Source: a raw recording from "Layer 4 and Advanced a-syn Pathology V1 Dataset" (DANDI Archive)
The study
Alpha-synuclein preformed fibrils, which seed Lewy-like aggregates, were injected into mouse primary visual cortex (V1), and neuronal calcium was later imaged there in vivo. The collection follows layer 4 activity 3-6 months after injection and, in another mouse line, activity at an advanced stage of pathology. The files do not say whether this mouse received fibrils or was a control.

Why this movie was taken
It is one visual stimulation run of many, 5 months after injection, labelled DG (read as drifting gratings); stimulus times are not stored. Live Scnn1a-Cre:GCaMP8s mouse, two-photon imaging in V1. GCaMP8s, targeted mainly to layer 4 excitatory neurons, brightens when they fire; it does not label aggregates. Left: fluorescence, fixed contrast, gamma 0.8. Right: same field, dF/F against each pixel's 30th percentile in this clip, 0% (black) to +67% (white); fine speckle is noise, embossed edges are tissue motion. The clip is an excerpt (raw frames 658-1257 of 1500, 10 Hz), 4 raw frames averaged per movie frame: 150 frames, 0.4 s apart, 0-59.6 s. Frames were rigidly aligned (largest shift 4 px), downsized and smoothed; bleaching was not corrected. Spatial scale not recorded; the picture may be rotated or mirrored.

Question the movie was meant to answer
Which labelled neurons change in calcium signal during the visual stimulation run, when, and how is this activity distributed across cells and time?

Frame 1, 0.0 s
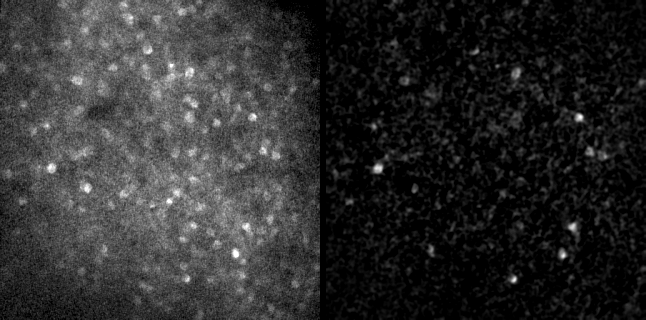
These are mostly layer 4 excitatory neurons in the visual cortex of a live mouse. Layer 4 is V1's main thalamic input layer: visual signals from the lateral geniculate nucleus excite these cells, local recurrent excitation amplifies them, and unlabelled inhibitory neurons restrain them. When a neuron spikes, voltage-gated channels admit calcium, GCaMP8s binds it and brightens, and the signal fades over hundreds of milliseconds as calcium is pumped out, so each 0.4 s frame sums a burst rather than single spikes. Drifting gratings normally recruit subsets of cells tuned to orientation and direction. The run asks which neurons respond and when; in the wider study, whether synuclein pathology alters that, though this mouse's treatment is unknown.

Dozens of somata stand out from a haze of neuropil and out-of-focus fluorescence, and a dark gap among them is probably a blood vessel. Only about ten cells are clearly above their own baseline, widely scattered, so activity is sparse. One moderately active soma is a ring, as expected when the indicator is kept out of the nucleus. Several bright somata show little dF/F, so resting brightness, which also reflects indicator level, is no measure of firing. Whether a grating is on screen now cannot be told.

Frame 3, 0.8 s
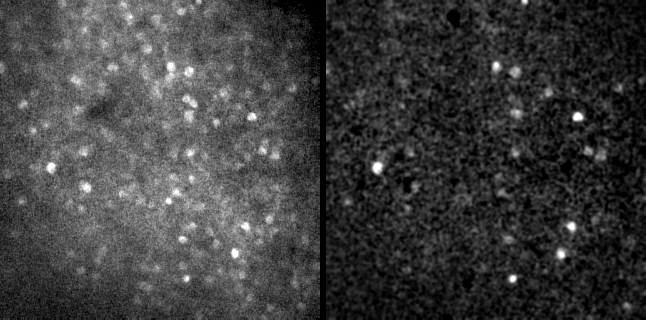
More layer 4 neurons join the active set while most of those already active keep firing, so calcium builds up rather than decaying. One soma in the upper middle of the field rises from near baseline to among the brightest within 0.8 s, while its neighbour was already active. This fits a fresh burst, with calcium entering faster than it is cleared. A strongly active cell across the field jumps by 0.4 s and holds. Another on the opposite side climbs throughout, as do three in the lower part, probably through continued spiking. Several weaker cells also appear, still scattered among quiet neighbours.

The tissue between somata brightens too, which could reflect activity in dendrites and axons. However, dark patches and altered cell outlines suggest the tissue shifted, so faint gains and losses are uncertain. Shared visual drive or a change in arousal could explain the near-synchronous rise; without stimulus times, neither can be chosen.

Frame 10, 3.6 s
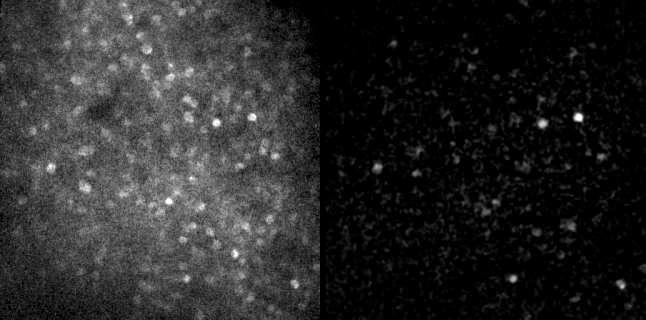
The active set turns over: many neurons of the first burst stop firing enough to hold their calcium up, while others start. The upper-middle soma that had surged fades to near baseline by 2.0 s and its neighbour loses about half its signal, while two lower cells are low by 2.4-2.8 s, consistent with calcium extrusion once spiking slows. The strong cell on the opposite side declines more slowly and incompletely, probably with some continued firing. One neuron stays bright throughout, so it is probably still spiking. A soma near the lower edge, active from the start, dips around 2.4 s and recovers, suggesting renewed firing.

New recruits come in one by one: a soma near the lower corner by 2.4 s, and another near the persistent cell, abruptly by 3.2 s; both remain active at 3.6 s. A changing grating engaging differently tuned cells could produce this handover, but so could spontaneous activity.

The between-cell signal rises and falls across the field from frame to frame, dropping sharply at 3.6 s, so the earlier neuropil brightening is weak evidence of activity; motion or brightness fluctuation may explain it.

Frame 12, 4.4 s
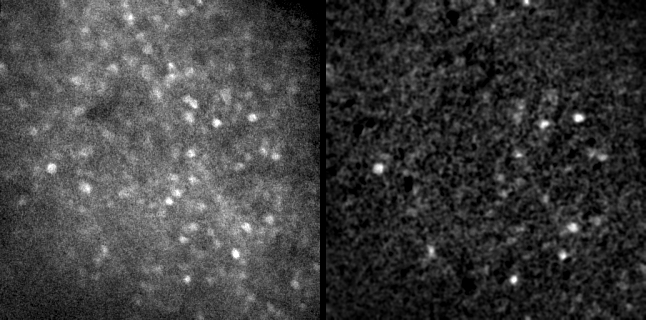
The active set keeps turning over, with some neurons sustaining their calcium while others start or stop. The adjacent pair, made up of the persistent cell and its recent recruit, stays strongly active, as does the soma near the lower edge, so all three probably keep spiking. A soma on the far side of the field from the pair recovers from its low at 3.2 s to a strong signal by 4.0 s and holds it, which suggests renewed firing on top of calcium not yet cleared. A lower neuron on the pair's side also rises steadily, a return after its fade around 2.8 s, and a weaker one in the lower part of the field emerges at 4.0 s and strengthens. Meanwhile the cell near the lower corner dims at 4.0 s and is almost gone by 4.4 s, consistent with calcium extrusion after its burst.

A mid-field soma rises at 4.0-4.4 s, having last been active around 1.6 s. Another lower cell gains signal beside a dark edge, so movement may explain it. The field-wide background rebounds alongside shifted outlines, again weak evidence of neuropil activity.

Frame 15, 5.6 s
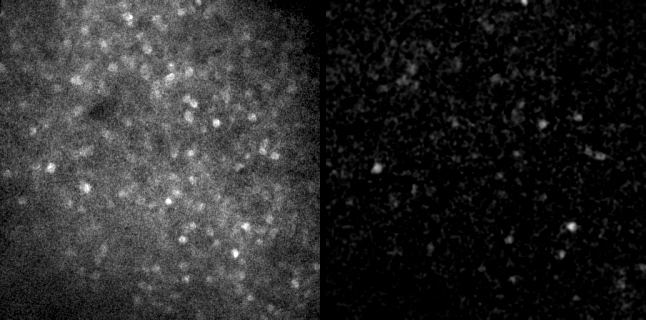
The active set contracts: several layer 4 neurons stop firing enough to sustain their calcium, and few new ones replace them. The soma near the lower edge fades stepwise to a weak signal by 5.6 s, and the outer member of the adjacent pair drops sharply from 4.8 s. Both also dim against their neighbours in raw fluorescence, consistent with calcium extrusion outpacing entry. The pair's inner member falls less, and the lower neuron on that side stays the strongest, so both probably keep spiking. The far-side soma also remains active but weaker.

The mid-field soma is confirmed: it holds its signal from 4.4 to 5.2 s and has lost about half by 5.6 s, a short burst that resembles its earlier one at 0.8-1.6 s. Firing twice about four seconds apart could mean repeated input. A lower neuron brightens from 4.8 s and still stands out in raw fluorescence at 5.6 s.

Background signal falls across the whole field, probably partly from a focus shift or brightness change, so it exaggerates these declines. A grating ending could explain the quieting, but so could spontaneous fluctuation.

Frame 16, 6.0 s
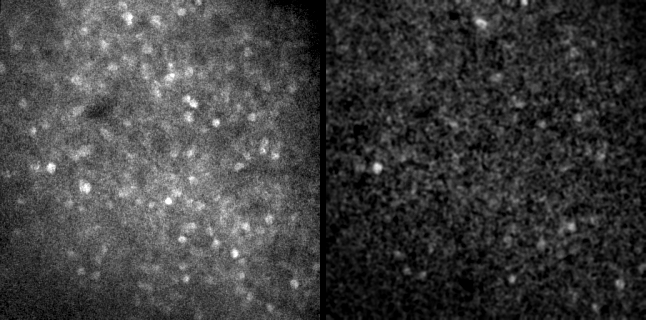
Activity hands over again: neurons that had carried the previous seconds slow or stop firing, while a new one bursts. The lower neuron on the pair's side, strongest until now, drops sharply, and the pair's inner member weakens further without reaching its baseline. The lower cell that brightened from 4.8 s also fades into the background. Because the between-cell signal rises across the whole field, these declines are more credible than those at 5.6 s. They fit calcium extrusion after spiking slowed, although the altered outlines mean a small focus shift could contribute.

A soma near the upper edge jumps from near baseline to one of the brightest within 0.4 s and also brightens in raw fluorescence, so a fresh burst is likely. The far-side soma stays strongly active, probably still spiking. Weak gains in several lower cells, including the one near the lower corner, are no firmer than the background rise. Such staggered changes suggest cell-specific drive rather than one shared switch, but cannot separate visual from spontaneous activity.

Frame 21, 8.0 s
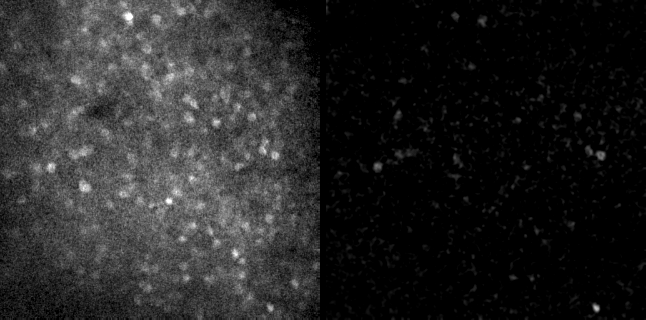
Layer 4 activity passes through a brief, scattered recruitment, then narrows to a few cells. At 6.4 s three mid-field somata and one in the upper part of the pair's side brighten together. The lowest of the three peaks at 6.8 s, also in raw fluorescence, and all four are weak or lost by 7.6 s, fitting short bursts followed by calcium clearance. Shared input could have driven them, but dark patches near the upper edge show that tissue was moving, so their synchrony is uncertain.

The upper-edge soma holds its calcium until 6.8 s, then falls. The far-side soma fades by 7.6 s and partly recovers at 8.0 s. A neuron near the lower corner behaves differently: it rises by 7.2 s and stays strong, probably through continued spiking.

At 8.0 s background collapses field-wide, from a focus or brightness change or a joint quieting of neuropil. Two adjacent somata near the pair's side edge brighten against it. They are not the earlier pair but two neighbours beyond it that had been moderately active in the first seconds and had faded by 7.2 s. That makes renewed firing credible, though one frame cannot confirm it.

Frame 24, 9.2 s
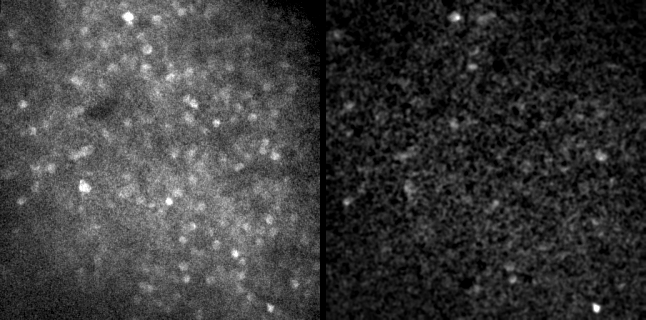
Layer 4 activity shifts again between scattered cells while one neuron keeps up its drive. The neuron near the lower corner stays strong in every frame, so it has now held its calcium for about two seconds, which suggests sustained spiking rather than one decaying burst. The far-side soma loses its brief recovery by 8.8 s and also dims in raw fluorescence. Because the field-wide background is rising, this loss is credible and fits calcium extrusion.

Two cells near the far-side edge emerge: the lower is visible from 8.4 s and strongest at 8.8 s, and the upper also brightens in raw fluorescence by 8.8 s. Both persist at 9.2 s, probably after fresh firing. Of the two adjacent somata that brightened at 8.0 s, the inner fades and the outer holds a moderate signal and stands out at 9.2 s, so renewed firing there is now supported.

An upper-edge soma, weakly raised since 7.2 s, climbs over 8.8-9.2 s, consistent with a new burst. Weaker simultaneous gains remain doubtful, as the background rebound may reflect focus or brightness.

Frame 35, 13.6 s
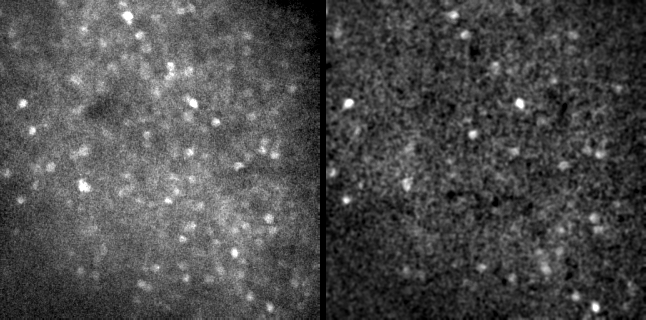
Layer 4 activity broadens again as a new set of neurons builds up calcium on different schedules. A soma in the upper middle of the field rises from 9.6 s and stays very strong from 12.0 to 13.6 s. It also brightens in raw fluorescence, so spiking probably intensifies and continues. Its near neighbour, the inner member of the first pair, is active only from about 10.4 to 12.4 s, so the two receive or integrate drive differently.

Near the side edge, one soma is strong at 12.0 and 12.8 s and declining by 13.6 s, while the cell just above it peaks at 13.2 s and is still strong, a local handover in which calcium is cleared from one as the other fires. The large soma farther in stays active from about 10 s. The upper-edge soma falls by 10.8 s and rebounds at 12.0 s, suggesting repeated bursts. The two adjacent somata near the opposite edge are strongly co-active at 12.0 s, about four seconds after they brightened together at 8.0 s.

The neuron near the lower corner and the lower side-edge cell remain active, probably from sustained or repeated firing. Two compact somata appear only at 13.6 s; weaker gains then may reflect the field-wide background rise.

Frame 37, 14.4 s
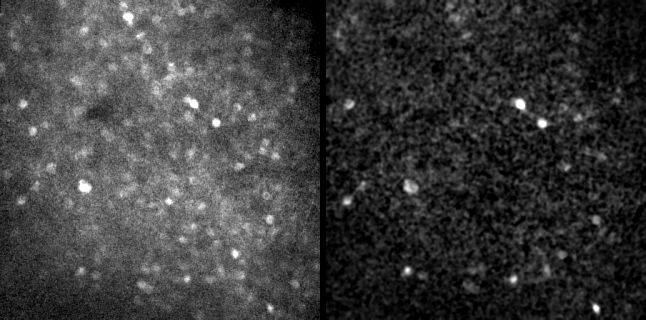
Layer 4 activity narrows onto fewer cells and again changes hands, with new bursts starting as others end. The upper-middle soma stays very strong, so it probably keeps spiking, and a soma close beside it, the neighbour last active until about 12.4 s, climbs from a weak signal to among the brightest. It also brightens in raw fluorescence, which makes a fresh burst likely. Two lower cells likewise rise stepwise. All three do so while field-wide background falls, which makes calcium entry more credible than a brightness artefact.

The side-edge cell that had just taken over weakens, and the compact mid-field soma is lost by 14.4 s, fitting a short burst followed by calcium clearance, although the background drop exaggerates both declines. The lower side-edge cell dips and recovers, perhaps renewed firing. The neuron near the lower corner stays active. The large soma seems to broaden because a second soma touching it switches on at 14.4 s, so two adjacent neurons are now co-active.

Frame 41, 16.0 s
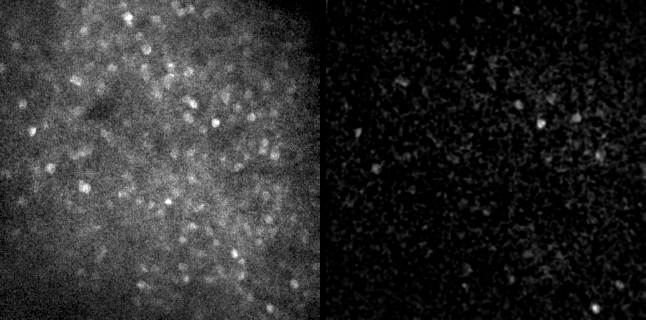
The layer 4 population quiets as several neurons stop firing enough to hold their calcium, while a smaller, weaker set takes over. The large soma and its touching neighbour brighten at 14.8 s; the large one fades to near baseline by 16.0 s. The two lower cells that had just risen are mostly lost by 15.6 s, and the lower side-edge cell fades too, consistent with calcium extrusion after short bursts. In the upper-middle pair, one member declines by 16.0 s and the other more slowly, so the latter may still be spiking. The neuron near the lower corner remains the most persistent.

Against this decline, a side-edge soma between the earlier active cells and two somata on the opposite side, one of them the outer member of the first pair, are raised at 14.8 s and remain detectable at 16.0 s, which supports fresh firing. The far-side soma re-emerges only at 16.0 s, also in raw fluorescence.

Background falls field-wide, exaggerating the quieting. Lows at 3.6, 8.0, 11.6 and 15.6-16.0 s lie about four seconds apart, although another came at 5.6 s. Other grating runs of this dataset show a 4 s rhythm that spontaneous runs lack, so a repeating stimulus that drives neuropil as well as somata becomes more likely than focus alone.

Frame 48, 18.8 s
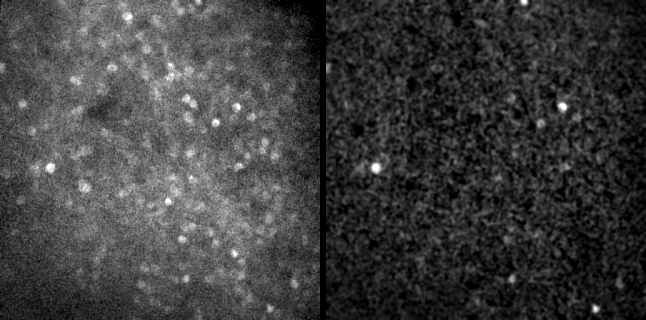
Layer 4 activity stays sparse but recovers in waves, with neurons bursting, clearing calcium and, in one case, firing again. The far-side soma, active in the first seconds and back at 16.0 s, surges at 16.4 s, weakens through 18.0 s, then climbs to its strongest at 18.8 s with matching raw fluorescence. This probably reflects two bursts rather than one long discharge. Its companion nearer the vessel-like gap fades away, while another soma beyond it peaks at 16.8 s and declines slowly.

At 16.8 s several scattered somata, including a side-edge cell, stand out against low background, so their firing is credible; the side-edge cell is lost by 18.4 s. An upper soma then rises steeply at 18.4-18.8 s as a near neighbour dims gradually, another local handover. One upper-edge cell is active only around 18.0-18.4 s, while a second takes over. The neuron near the lower corner remains active throughout, probably with continued firing.

Field-wide background jumps at 18.8 s, so weak gains then are doubtful. Such staggering fits cell-specific drive, visual or spontaneous.

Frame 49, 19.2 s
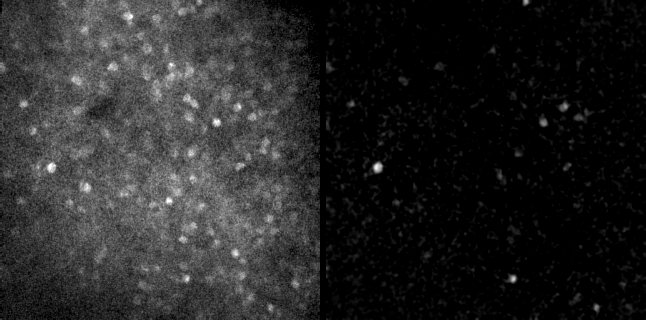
The active layer 4 set contracts within 0.4 s, but not uniformly: some neurons slow or stop firing while others keep up their drive. The upper soma that had just surged loses nearly half its signal against its surroundings and also dims in raw fluorescence, which fits a short burst followed by calcium clearance. Its near neighbour, which had been dimming, holds or slightly gains, so it is probably still spiking and the handover is partly reversed.

The far-side soma stays strong, probably from continued firing in its second burst. A lower soma, weak at 18.8 s, becomes one of the brightest cells in dF/F and also brightens in raw fluorescence, making fresh calcium entry credible. The neuron near the lower corner, persistent until now, weakens sharply, as does the upper-edge cell.

The background collapses field-wide with a slight tissue shift, probably exaggerating these declines. Whether a grating ended cannot be told.

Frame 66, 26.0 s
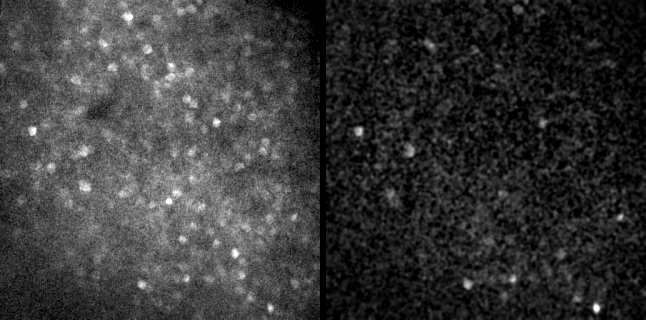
Layer 4 drive moves to a new dominant neuron while several others switch on and off around it. On the opposite side, the soma in its second burst is lost by 20.4 s, just as a near neighbour turns on from baseline. That neighbour dips at 21.6 s, then stays very strong from 22.4 to 24.8 s, with matching raw fluorescence. Several seconds of high calcium probably require repeated or sustained spiking. The earlier soma reappears at 21.6 and 24.8 s and fades after each, suggesting further short bursts.

Several upper somata are co-active at 20.4-21.6 s, weaken, partly return at 23.6 s and are mostly lost by 26.0 s. Shared input is possible. The lower soma holds until 22.4 s and weakens, while another nearby appears at 23.6 s, lapses and returns. The neuron near the lower corner recovers and is strongest at 26.0 s, so its drop at 19.2 s was only a lull. A side-edge cell and one near the dominant neuron also emerge late. The raised background at 26.0 s makes weaker gains doubtful.

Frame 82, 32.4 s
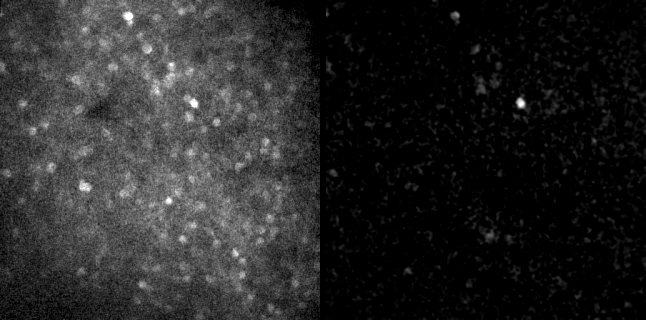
Much of the layer 4 active set turns over, and the longest-active neuron finally quiets. The neuron near the lower corner stays strong to 28.0 s, then declines unevenly and is lost in dF/F by 32.4 s, with matching dimming in raw fluorescence, so its spiking probably slowed before stopping. Two lower cells persist to about 30.4 s, then also fade.

An upper-edge soma, previously active from about 7 to 15 s, turns on again at 28.0 s, peaks at 29.2 s and decays slowly, keeping some signal at 32.4 s. This fits a strong burst with tapering firing. The upper-middle soma that was very strong around 10-16 s returns by 29.6 s, weakens at 31.2 s, then is the brightest cell at 32.4 s despite low background, which makes a second burst credible.

At 31.2 s several upper-middle, mid-field and lower somata are briefly co-active, and nearly all are weak or lost by 32.4 s. Shared input is possible, but altered outlines limit confidence. The field-wide background drop probably exaggerates the final quieting.

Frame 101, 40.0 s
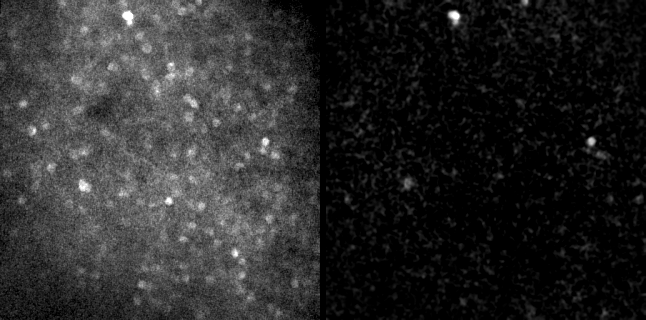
Layer 4 activity concentrates in one re-activated neuron, while most others fire only short, scattered bursts. The upper-edge soma rebounds by 33.6 s and remains strong to 40.0 s, with matching raw fluorescence. Because it persists while field-wide background rises and falls, repeated or sustained spiking is likely, and its earlier decay was a lull rather than the end of its activity.

The upper-middle soma clears its calcium by 34.8 s, fires again by 37.6 s, then is nearly lost by 40.0 s. A side-edge soma builds from a weak signal at 36.0 s to a peak at 38.8 s and is still bright at 40.0 s, so its drive probably outlasts one brief burst. A soma below the vessel-like gap stays moderately active; the neuron touching it is mostly quiet.

Several somata are briefly active at 34.8 s, and some of the same cells fire again at 38.8 s, one 4 s cycle later. Background is low at both times, so this co-activity is credible and fits input that repeats every four seconds, probably the grating sequence.

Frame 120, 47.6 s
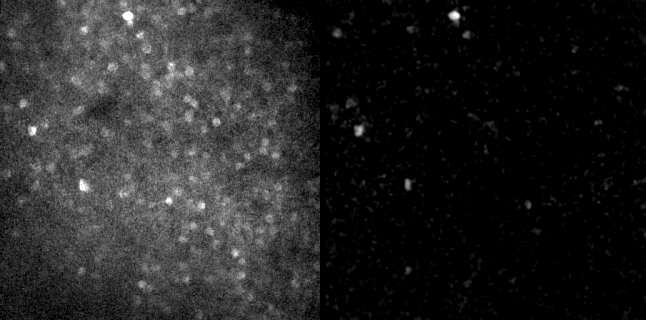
Layer 4 activity keeps one dominant neuron while its other main contributors change over. The upper-edge soma remains raised, as it has been since 33.6 s, but it eases to roughly a third of its level at 43.2-43.6 s and surges back by 44.4 s. That 14 s span far outlasts GCaMP8s decay, so repeated rather than steady spiking is likely. The side-edge soma fades by 41.2 s and is lost by 42.4 s even as background rises, making calcium clearance after its burst credible.

A soma beyond the vessel-like gap, the one that dominated around 22-25 s, turns on again between 42.0 and 42.4 s and is still active at 47.6 s after dips at 43.6 and 47.2 s, with matching raw fluorescence. The upper-middle soma, active at 41.2-42.8 s, then fades. The soma below the gap strengthens by 45.2 s while the neuron touching it stays near baseline, so its narrower outline means that only one of the two is firing.

Several weaker cells also appear by 45.2 s, and some persist despite the field-wide background drop at 47.6 s, supporting real activity. These different time courses argue against one shared on-off signal.

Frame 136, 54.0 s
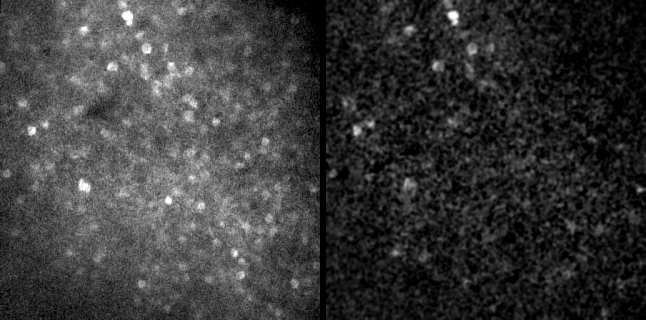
Layer 4 activity remains concentrated in the long-active upper-edge neuron, while others fire in short, often repeated bursts. That neuron stays above baseline, with rises around 49.2 and 53.2-54.0 s and a dip at 52.0 s, so its drive of about 20 s probably consists of repeated bursts on a raised level, spaced about four seconds apart.

The soma beyond the vessel-like gap stops looking continuously active: it is lost in dF/F at 50.8 s, strong at 52.0 s, weak at 52.8 s and strong again at 54.0 s. A close neighbour is detectable at 48.8 and 54.0 s, perhaps through shared input. Across the field from the gap, the upper soma that had surged at 18.8 s goes from near baseline at 49.6 s to the brightest cell at 50.8 s, with matching raw fluorescence. Only a weak trace remains at 52.0 s, a clear single burst followed by calcium clearance.

An upper-middle soma active at 48.8 s returns as a ring at 54.0 s, probably a second burst. Weaker gains then are doubtful because background rises field-wide. The soma below the gap changes outline because its touching neighbour fires at 52.0 s.

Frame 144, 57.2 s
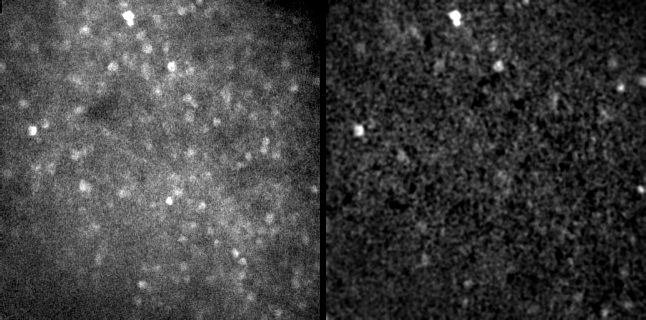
Layer 4 activity lulls and then rebuilds, largely through neurons that have fired before. The upper-edge neuron weakens to 55.6 s, then climbs to very strong by 56.8-57.2 s, so its drive eases and renews rather than staying constant. The soma beyond the vessel-like gap is nearly lost at 55.2 s and becomes very bright by 57.2 s, also in raw fluorescence, supporting another burst. Its close neighbour is co-active at 56.8 s but weakens at 57.2 s, so any input they share does not keep them in step.

Other cells fire briefly. A lower mid-field soma flashes at 54.4 s and is mostly gone by 55.6 s, while one near the lower edge peaks at 54.8 s and fades, consistent with calcium clearance. The upper-middle ring cell returns at 56.0 s, then weakens but keeps some signal as a near neighbour jumps at 57.2 s, with matching raw fluorescence.

Field-wide background falls to 55.6 s and rebounds at 57.2 s, exaggerating both phases. The low at 55.6 s follows those at 51.2 and 47.6 s by about four seconds each, so the lull probably marks the end of a stimulus cycle.

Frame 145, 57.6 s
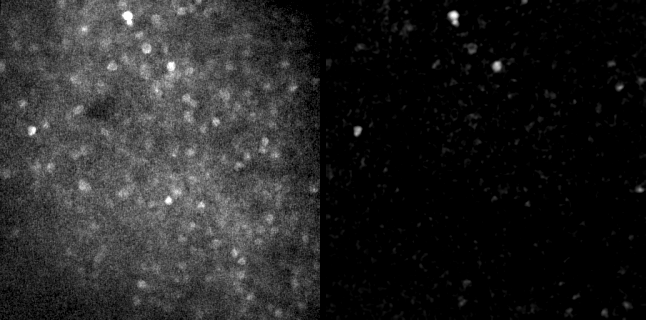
The few strongly driven neurons keep their calcium up, while support for the weaker activity largely disappears within 0.4 s. The upper-edge neuron, the soma beyond the vessel-like gap and the upper-middle cell that had just jumped remain clear in dF/F and bright in raw fluorescence, so the last cell's burst was real and has not ended. Their dimming in dF/F matches a field-wide background collapse, so it need not mean less firing.

The upper-middle ring cell shows a faint ring again, but against its surroundings it has barely changed since 57.2 s. It therefore kept a low level of calcium beside its active neighbour and was only hidden by the bright background, so the apparent handover between them was not exclusive.

The side-edge cells weaken but leave traces, while a soma below the gap is lost. The speed and breadth of the drop point to focus or brightness change rather than shared silencing, so whether these weaker cells stopped firing is uncertain.

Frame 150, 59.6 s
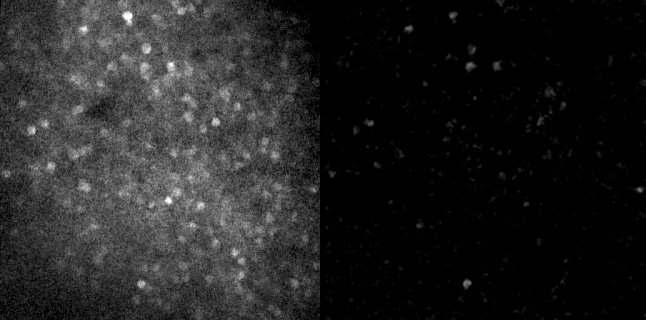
Layer 4 activity passes to other cells once more as the clip ends. The soma beyond the vessel-like gap declines stepwise from 58.0 s, the upper-middle cell falls by 58.4 s, and the long-active upper-edge neuron weakens too. These declines begin while field-wide background is no longer falling, so slowed spiking and calcium extrusion are credible, although all three keep some signal.

A soma near the lower edge climbs from a trace to the brightest cell at 58.8 s and outlasts the background drop at 59.6 s, also in raw fluorescence. This burst comes four seconds after its previous peak at 54.8 s. A lower mid-field cell is briefly active around 58.4 s, likewise four seconds after its flash at 54.4 s. Such matched repeats fit input that recurs every 4 s, probably the grating sequence, while their offset from each other suggests different tuning or timing. Another soma, below the upper-middle ring cell, builds from 58.0 s and persists, and the neighbour of the soma beyond the gap reappears as that soma fades.

The ring cell dims to near baseline by 58.8 s and shows weakly again at 59.6 s, when background is lowest, so its return is uncertain.

